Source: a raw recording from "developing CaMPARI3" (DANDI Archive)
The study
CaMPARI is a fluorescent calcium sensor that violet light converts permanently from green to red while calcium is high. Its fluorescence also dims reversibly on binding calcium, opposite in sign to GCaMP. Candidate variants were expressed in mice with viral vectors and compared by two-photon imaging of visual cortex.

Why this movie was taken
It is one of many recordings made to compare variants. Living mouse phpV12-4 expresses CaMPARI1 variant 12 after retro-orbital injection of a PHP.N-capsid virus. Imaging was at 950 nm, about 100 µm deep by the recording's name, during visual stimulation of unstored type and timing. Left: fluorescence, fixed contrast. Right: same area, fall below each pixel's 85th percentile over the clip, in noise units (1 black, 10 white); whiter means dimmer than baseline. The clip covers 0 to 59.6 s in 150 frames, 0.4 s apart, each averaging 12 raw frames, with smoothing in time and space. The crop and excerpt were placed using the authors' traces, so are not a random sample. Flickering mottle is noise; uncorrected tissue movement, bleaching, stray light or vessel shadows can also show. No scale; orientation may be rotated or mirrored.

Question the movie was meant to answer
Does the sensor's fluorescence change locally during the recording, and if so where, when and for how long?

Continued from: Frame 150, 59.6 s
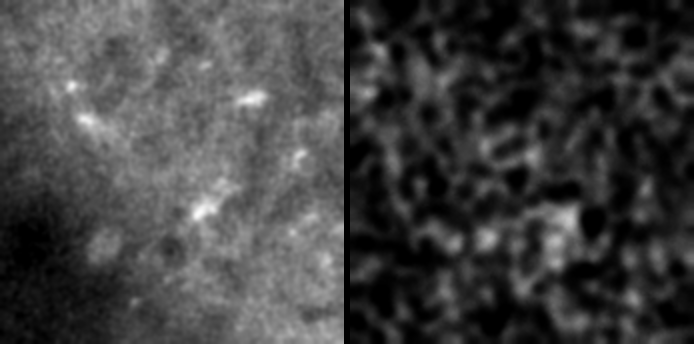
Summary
Neurons in superficial visual cortex admit calcium through voltage-gated channels when they fire, and pumps and exchangers then remove it. Calcium binding dims this sensor, so activity appears as a reversible loss of fluorescence. The labelled tissue, mostly fine neuropil with a few bright processes, stayed near its low-calcium baseline until about 12 s, when weak, diffuse dimming appeared.

One rounded probable soma beside the vessel shadow then responded. It began to fade at 13.2 s, and its dip built in steps to a loss of about 14% at 18.0 s. It began recovering by 18.8 s and reached flicker level by about 21.2 s. Sustained spiking followed by calcium clearance probably explains this.

Weaker, briefer dips over the same soma near 24, 36, 39, 43, 47 and 55 s did not develop into a second burst. The one at 46.8 to 47.2 s was the clearest. The neuropil wavered repeatedly by 1 to 2% and dimmed most at 58.8 to 59.6 s, but bright and plain tissue faded together, so a shared change in light explains this at least as well as calcium.

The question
Yes: fluorescence fell locally in one probable soma beside the vessel shadow, for about 8 s (13.2 to 21.2 s), or 5 to 6 s at half depth. The frames from 13.6 to 18.4 s show the dip building within the cell, and those from 18.8 to 21.6 s show recovery of about nine-tenths of it. The tissue moved by less than a hundredth of the soma's width and nearby processes did not share the dip, so calcium is much likelier than movement, and recovery rules out bleaching.

The movie answers where, when and how long clearly for this one event. The soma's later small dips are possible calcium rises near the noise limit, and weak changes elsewhere cannot be separated from noise or blood absorption. It cannot show whether a stimulus caused the response, nor how many spikes it contained.

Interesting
1. The soma's calcium signal rose in steps over about 5 s, then lost half its depth in under 2 s. In another recording from this mouse, a neuron with the same variant dimmed fully within about 1.6 s and half recovered about 1.3 s later. The fall here is thus near what the sensor shows after a brief event, while the rise is much slower, which suggests repeated or accelerating firing. Confidence is moderate, because the cell type is unconfirmed; a glial cell could also give slow signals. Cell-type markers and simultaneous electrical recording would test this.

2. A weak spot beside the soma appeared at 15.2 s, peaked at 15.6 s and had mostly faded by 16.8 s while the soma stayed dim. A thin dendrite or neighbouring axon might clear calcium faster. Confidence is low, because spots as strong arose where no process was visible. Faster, higher-resolution imaging with the cell's dendrites traced, over repeated events, would show whether they are linked.

3. Neuropil dimming recurred for several seconds at a time, including after 58.8 s, without measurable movement or blur. It could reflect arousal-linked synaptic activity or blood-volume changes; in mouse visual cortex, gratings lower even GFP signals, attributed to blood absorption [PMC12119086]. Confidence is low. A calcium-insensitive reference fluorophore, with pupil and running records, would separate these.

